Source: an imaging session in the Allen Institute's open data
# Inhibitory cells that prefer repetition occupy a band of visual cortex

When a repeating picture is replaced by a new one, visual cortex usually responds more strongly. Most of the 456 inhibitory neurons recorded in this mouse did so. But in a band between about 190 and 280 µm below the surface, a fifth of the cells did the reverse. Their response roughly halved when the picture changed, and their activity needed eight to ten repetitions to recover. A change therefore redistributed inhibitory activity across the depth of the cortex for several seconds, and it went on doing so after the mouse had stopped reporting changes.

A second surprise came from the moments before and after the task. About a third of the cells were far more active without the pictures than with them.

## The circuit and the experiment

Inhibitory neurons of primary visual cortex fall into a few families. Parvalbumin (PV) cells inhibit the cell bodies of excitatory neurons, and somatostatin (SST) cells inhibit their dendrites. Cells containing vasoactive intestinal peptide (VIP) mainly inhibit SST cells, and layer 1 has inhibitory types of its own. Here all of these families could express the calcium indicator jGCaMP8s. They were seen together but without labels, so every family name attached to a cell below is a guess.

The mouse, a 20-week-old female from the Allen Institute's learning project, was at an early stage of training. Eight planes, 400 µm wide and 36 to 314 µm deep, were imaged 9.5 times a second. They cover roughly layers 1 to 3. For an hour a striped grating flashed for 0.25 s every 0.75 s, with grey in between. After a median of 13 flashes it switched between vertical and horizontal, and a prompt lick earned water. There were 264 such changes, 16 of which came with free water. Each orientation came in two versions, rotated 180° from each other. The mouse was free to run on a disc and mostly did.

Signal sizes below are percentages of a cell's baseline fluorescence. A "response" is the rise from just before a flash to 0.2–0.35 s after its onset. Activity stayed locked to the flashes all hour, although absolute times are uncertain by a few tens of milliseconds. An ordinary repeated flash raised the signal in 332 cells and lowered it in 73. That split is approximate, because it depends on how much glow from the surrounding fibres, the neuropil, is discounted.

## Most cells favour a new grating

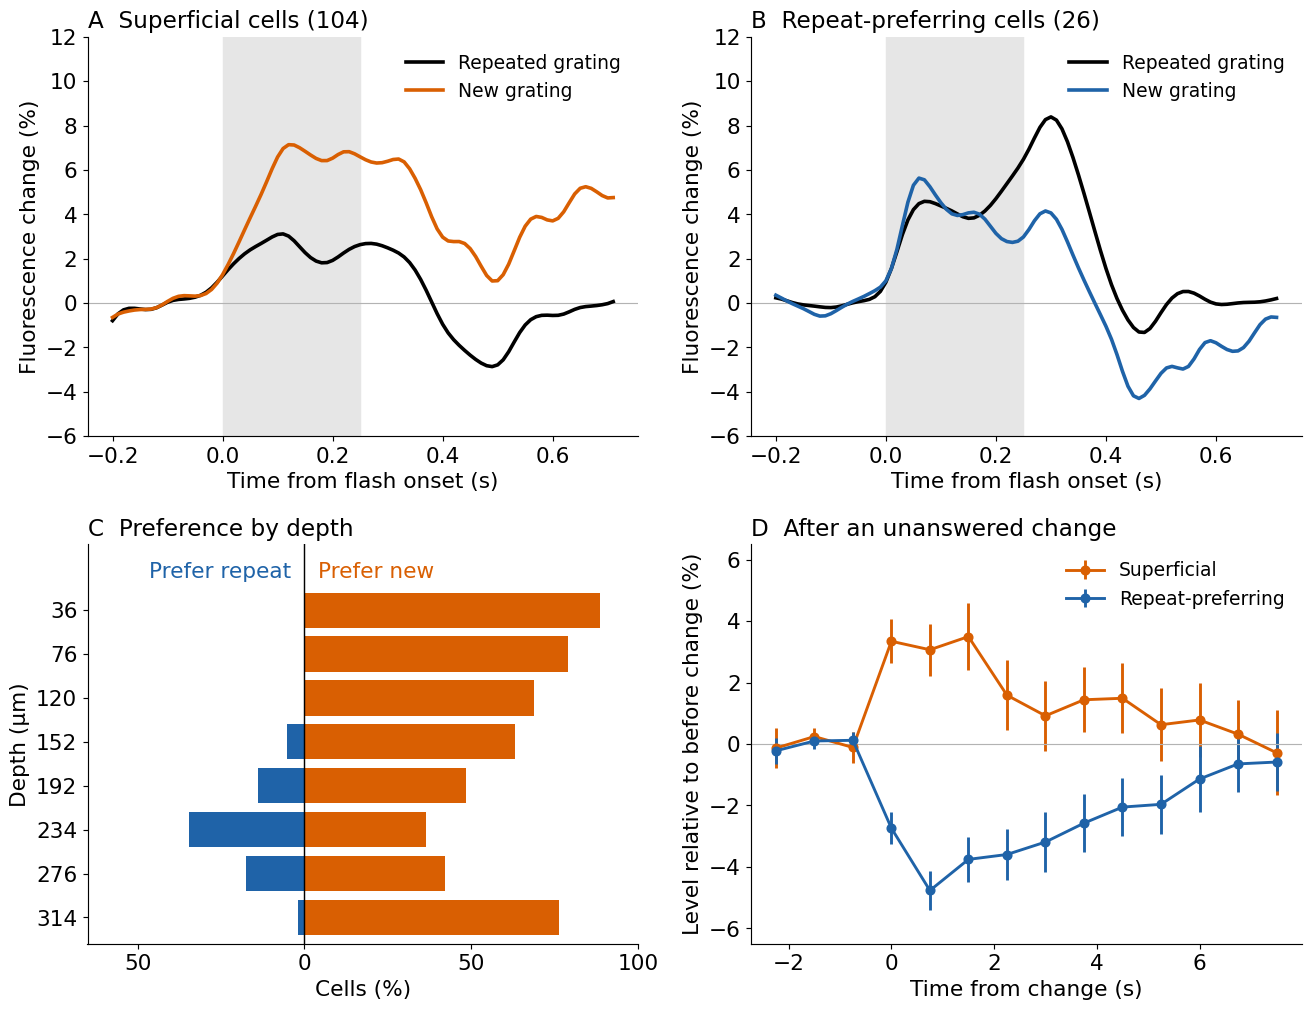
*Panels A, B and D show changes that drew no lick. Superficial cells lie at 36 and 76 µm. The cells in B and D were chosen on separate, rewarded changes. Shading marks the flash, and bars are standard errors.*

The average cell responded by 6.9% to the first flash of a new grating and by 3.8% to later repeats. The preference for the new grating was reliable in 283 cells, or 210 under a harsher neuropil correction. When an ordinary repeat was treated as a mock change, no cell showed any preference.

In proportion, the contrast was sharpest at the top of the cortex, where repeats evoked little. At 36 µm, 46 of 52 cells preferred the new grating, and the average response was about four times that to a repeat (5.6% against 1.3%). The superficial cells' advantage was present within about the first tenth of a second, and their activity stayed raised for the next two flashes. In absolute terms, however, cells in the deepest plane gained just as much, responding by about 11% against 6%. The preference was weakest in between, at about 190–280 µm.

Two layer 1 cells, 90 µm apart, were especially sensitive to change. One responded by 29% to changes and 6% to repeats, the other by 23% and 6%. The first gave nearly the same change response, 26–30%, whichever of the four gratings arrived. It signalled that something had changed while saying little about what.

The likely mechanism is adaptation. Inputs carrying the repeated orientation weaken, while those carrying the other orientation are fresh. A cell that pools both would respond to any switch. Nothing here requires the cortex to have made a prediction.

## A deeper band holds cells that favour repetition

Forty-two cells responded reliably less to a new grating than to a repeated one. None of them was among the 165 cells in the top three planes. Thirty-eight lay at 192–276 µm, including 18 of the 52 cells at 234 µm. Across that band they made up about a fifth of the cells, and twice as many still preferred the new grating. At 314 µm there was only one. The repeat-preferring cells were scattered across the field and had somewhat larger bodies than their neighbours at the same depths, 15.3 µm across against 13.8.

The preference held on independent trials. Twenty-six cells picked out on rewarded changes (leaving aside one dim, noisy outlier) were followed through 131 changes that drew no lick. Twenty-five kept the same sign, and the group responded by 2.7% to the new grating against 5.7% to repeats.

Their response unfolded in stages. The first peak, within 0.1 s, was about the same for new and repeated gratings (3.9% and 3.5%). From about 0.18 s, while the grating was still on the screen, activity built up again on repeats but sagged after a change. A final peak near 0.3 s was apparently a response to the grating's disappearance, since it came earlier or later when a flash ran slightly short or long. It survived the change, but started from a lower level. The cells' overall level then fell by nearly 5% on the next flash and climbed back steadily over 6–7 s. The superficial cells had lost most of their extra activity by 3 s.

The effect was present in the uncorrected signal of these cell bodies, where the loss was about a quarter of the response. The neuropil around them did not prefer repeats, although its preference for new gratings almost vanished at 234 µm. Nor did the effect depend on the mouse slowing down. On the 43 changes with the least slowing, the first-flash loss and the lasting drop were both still 3–4%. The loss did, however, appear for only three of the four gratings, with none for the horizontal grating that drove the population least.

An intact first peak suggests that the earliest visual input to these cells is unchanged, and that repetition acts on a later, perhaps local stage. Excitatory synapses onto SST cells are known to strengthen with repeated use, and SST cells become more active as a grating grows familiar over days (Hayden and colleagues, 2021). My guess is that the repeat-preferring cells are of this kind, held down after a change by the inhibitory cells that the change excites. PV cells are at least as plausible, since their responses grow over 6–8 s of continued stimulation, whereas those of about two-thirds of SST cells weaken (Heintz and colleagues, 2022). In either case, inhibition that builds with repetition could help to quieten responses to an unchanging scene.

## The change signal outlasts the mouse's interest

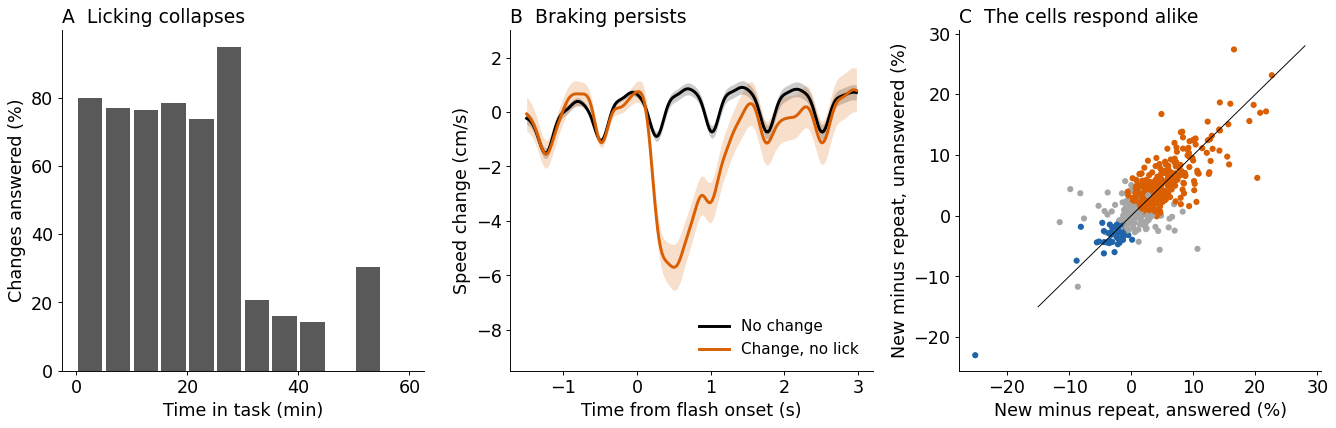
*Panel B shows running in the second half hour. In C each dot is a cell: orange prefers new gratings and blue prefers repeats. The isolated dot at lower left is the noisy outlier.*

For 31 minutes the mouse worked eagerly, if imprecisely. It answered 75 of 92 changes, but also licked at about a fifth of the repeats that followed a pause in licking. Then it largely quit, answering 16 of the remaining 156. It had not become drowsy, as its mean running speed rose from 10 to 22 cm/s.

The inhibitory cells' first response to a change was the same whether or not the mouse answered. The extra response to a new grating averaged 3.2% on answered changes and 3.2% on unanswered ones. Cell by cell, the two measures correlated at 0.79.

The change also still reached the legs. On 124 late changes without any lick, the mouse slowed by an average of 4.5 cm/s from about 24 cm/s, whereas repeats produced no net slowing. Many of these misses were therefore probably seen and then left unanswered. At this stage of learning, the early change signal in inhibitory cells looks sensory, and its average size says little about whether the mouse will lick. The match also held within each half hour, although with only 17 early misses and 16 late answers a small effect of engagement could be hidden.

## Activity dips after reward, by more than stopping explains

Between 0.75 and 2.25 s after an answered change, as the mouse drank, 223 cells became less active and only 30 became more active. Locomotion is the obvious suspect, since it is known to raise the activity of PV, SST and VIP cells alike during visual stimulation (Pakan and colleagues, 2016).

It did so here too. In the first 20 minutes, when the mouse both stood and walked, mean activity was 8% during standing and 19% during walking. About six cells in ten rose reliably, and very few fell. Most of the gain came in the first few centimetres per second, and faster running added nothing. This step-like dependence suggests a switch of arousal state more than a measure of speed.

Yet stopping accounted for little of the dip. Activity fell by 4.9% on the 72 rewarded changes that interrupted a run, but the mouse halted only briefly and averaged about 6 cm/s during the dip. Unrewarded pauses with a similar course of speed lowered activity by about 1% at most. The dip was about 2% at 36 µm and 6% at 234–276 µm, and it reached 10% in the repeat-preferring cells, which the change itself had already lowered.

Reward did not always lower activity. On the 13 occasions when the mouse was already nearly still, activity rose by 8.0% from its low resting level. My guess is that drinking brings a state of its own, more aroused than standing and less so than running. Water, licking and any movement of the brain that licking causes came together, so the dip need not be a reward signal as such.

## A third of the cells are far more active without the flashes

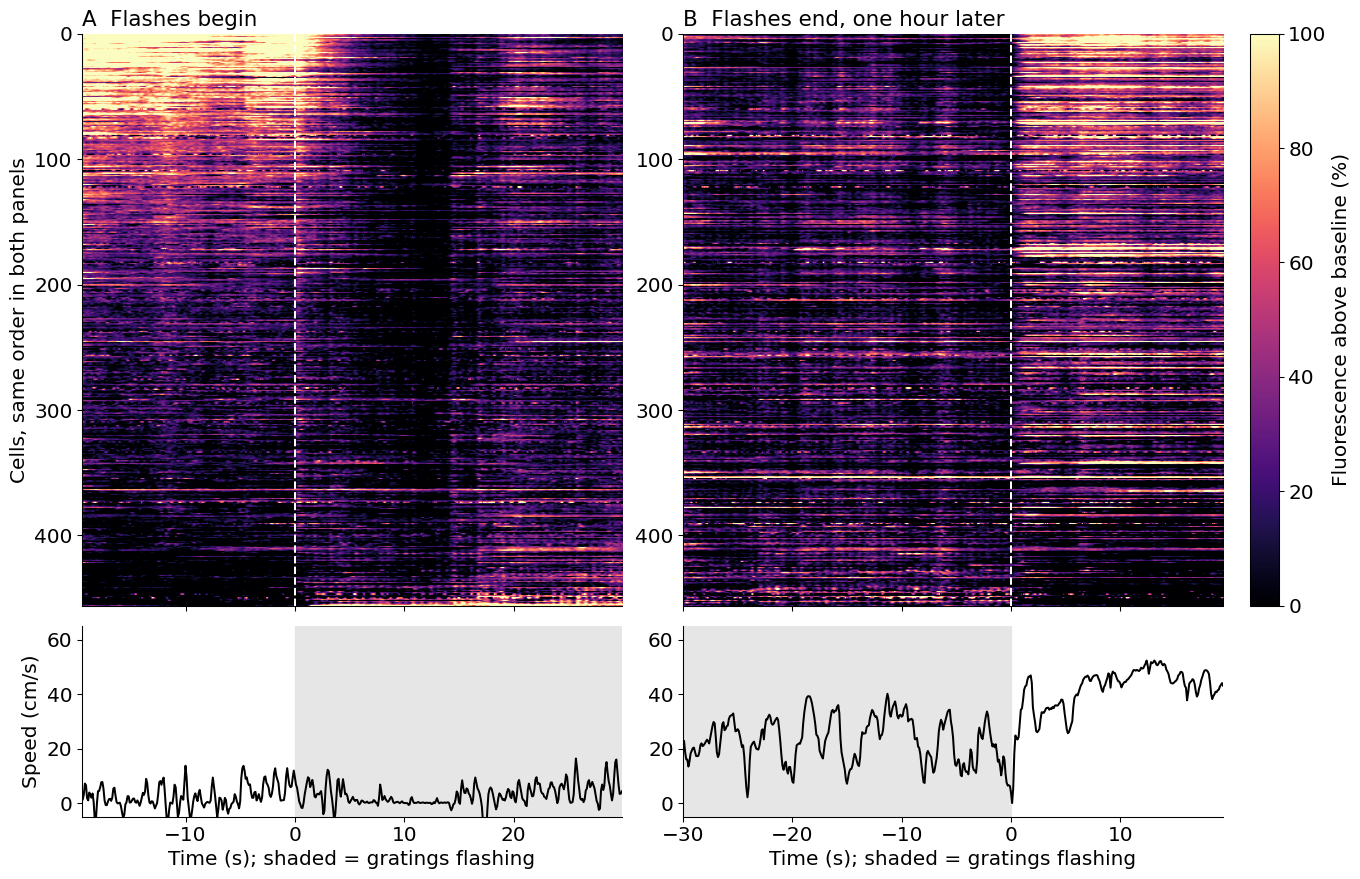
*Each row is a cell. Rows are ordered by how much activity fell when the task began, and the same order is used an hour later.*

The recording includes about 20 s before the first flash and 20 s after the last, when the screen was presumably grey. When the flashes ended, mean activity doubled, from 14% to 29%. A third of the cells, 149, rose further than they did in 99% of comparable stretches of the task, while 41 fell. The rise began about when the next flash was due and was largely complete 1.5 s later. It averaged 31% at 36 µm and just 1% at 314 µm. One layer 1 cell rose by 183%.

This happened only once, and the mouse broke into a sprint at the same time. But much the same cells had been active before the task, when it was only shuffling at about 3 cm/s (correlation across cells, 0.62). The third of the population that fell most at the start of the task went from 14% to 53% at its end. When the mouse ran equally fast during the flashes, those cells sat at only 12%, so running speed cannot explain their release. A jolt of arousal could explain part of it. Twice during the task, as the mouse began to walk, mean activity rose about as much, and those same cells climbed from about 11% to 37%. In no equally long stretch of flashes, though, did they exceed 42%.

These shifts dwarf the few percent evoked by a single flash, and single flashes predicted them poorly. About a third of the cells that rose with each flash were nonetheless released when the flashes stopped. The most strongly driven cells behaved more simply: 18 of the top 20 lost activity.

VIP cells are known to be suppressed by high-contrast gratings, opposite to SST cells (Millman and colleagues, 2020), and to ramp up when an expected image is omitted (Garrett and colleagues, 2020). A plausible reading is that a strongly driven minority keeps many other inhibitory cells suppressed, and that half a second of grey is too short for them to escape. If so, the apparent baseline between flashes is, for these cells, far from rest.

## Cells distinguish gratings that the task treats as the same

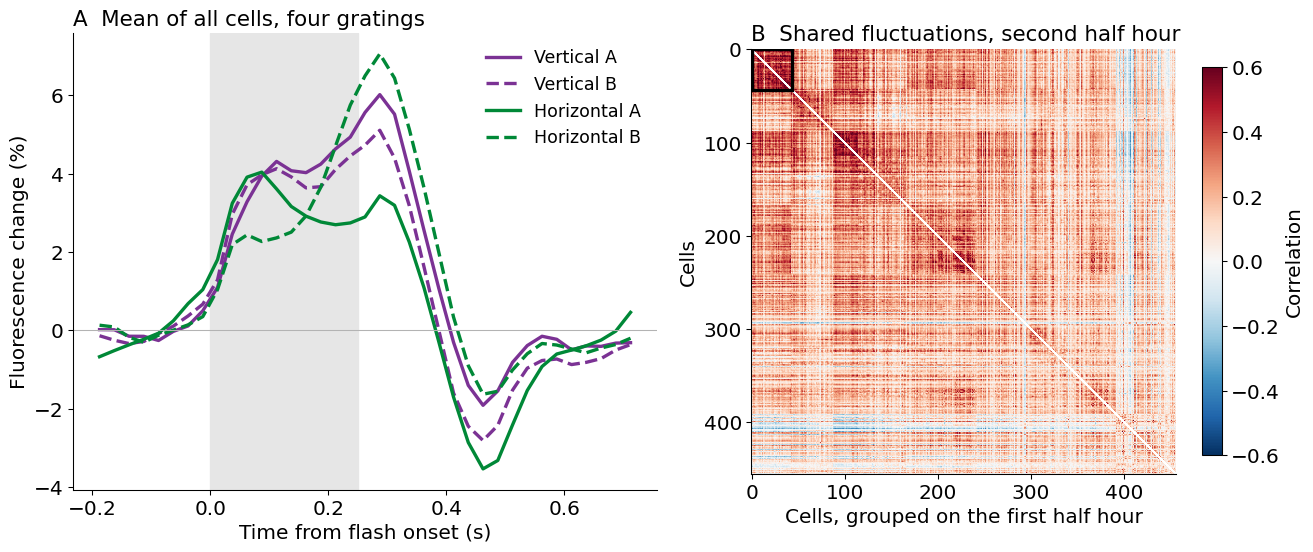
*Panel A shows repeated flashes. In B, correlations exclude the average effects of the gratings, running and licking. The box marks the tightest group.*

Inhibitory cells are often described as broadly tuned, yet 381 of these cells had reliably different activity levels for the four gratings, or about a quarter fewer under the harsher neuropil correction. Vertical was distinguished from horizontal by 265 cells. Just as many, 267, distinguished the two horizontal gratings, which meant the same thing in the task, and 142 distinguished the two vertical ones. One horizontal grating gave a strong early peak and a weak late one, and its partner gave the reverse. Their mean responses were 2.3% and 5.0%, and the neuropil shared the bias.

A half-turn presumably moves or swaps the light and dark bars. If the stripes were wide, as in the published protocol, a small patch of cortex may look mostly at a light bar in one version and a dark bar in the other. Inhibitory cells pooling their neighbours' activity would inherit that shared bias. Some apparent orientation preference could arise in the same way.

The pattern persisted through the grey. From the fourth flash onward, one imaging frame taken just before the next flash identified the grating 96% of the time in held-out stretches. Accuracy was only 29% after the first flash, 70% after the second and 88% after the third. This need not be a memory held in firing, because slowly clearing calcium would also accumulate and linger. It is unlikely to be a negative afterimage, since cells tended to keep the same preference in the grey as during the flash.

Preferences were largely stable. The population pattern from one half hour identified the grating in the other about 94% of the time. Of 250 cells that were selective in the first half, 65% kept the same favourite, against 77% when trials were divided at random, and 13 reversed their tuning. The modest drift may reflect the change in behaviour, or the 4–12 µm by which the focal planes moved.

## One small group fluctuates as a unit

Much of the cells' variation was tied to neither the gratings nor the measured behaviour, and part of that remainder was shared. A single common fluctuation, in which nearly all cells rose and fell together, carried 21% of it. Pairs of cells correlated at 0.17 on average, or 0.09 under the harsher neuropil correction. Distance mattered little: 0.18 within 50 µm and 0.14 beyond 300 µm.

One group stood out. Its 43 members, identified in the first half hour, correlated at 0.46 with one another in the second, against 0.19 with other cells. Members in different planes and more than 200 µm apart still correlated at 0.41, so they were not one cell seen twice. The group also remained distinct when neuropil fluctuations were discounted.

Thirty-four of its cells were grouped together again using the second half alone. Twenty-three of them lay at 76–120 µm, around the top of layer 2, and like their neighbours there they were small, about 12 µm across. Twenty were suppressed by each repeated flash, compared with about one in six cells overall. After an unanswered change their activity rose by 5% over the next three flashes, just when the repeat-preferring cells were quietest.

Small bodies, this depth and suppression by familiar flashes all fit VIP cells, which, like PV cells, are known to be strongly synchronised (Knoblich and colleagues, 2019). A common neuromodulatory input could bind them across the field. It is tempting to suppose that they silence the repeat-preferring cells after a change. The spontaneous fluctuations give no support to a simple seesaw, however: the two groups were positively correlated, at about 0.2, much like any other pair of cells.

## What this session leaves open

In this one mouse, a change of grating raised inhibitory activity near the surface and in the deepest plane, mainly for about two seconds. It lowered activity in a minority of the cells between them for six or seven. Each depth was sampled by a single plane, and neither excitatory cells nor the pupil were measured. Whether the repeat-preferring cells are one molecular type, whether training created their preference, and what their slow recovery does to the excitatory cells around them all remain unknown.

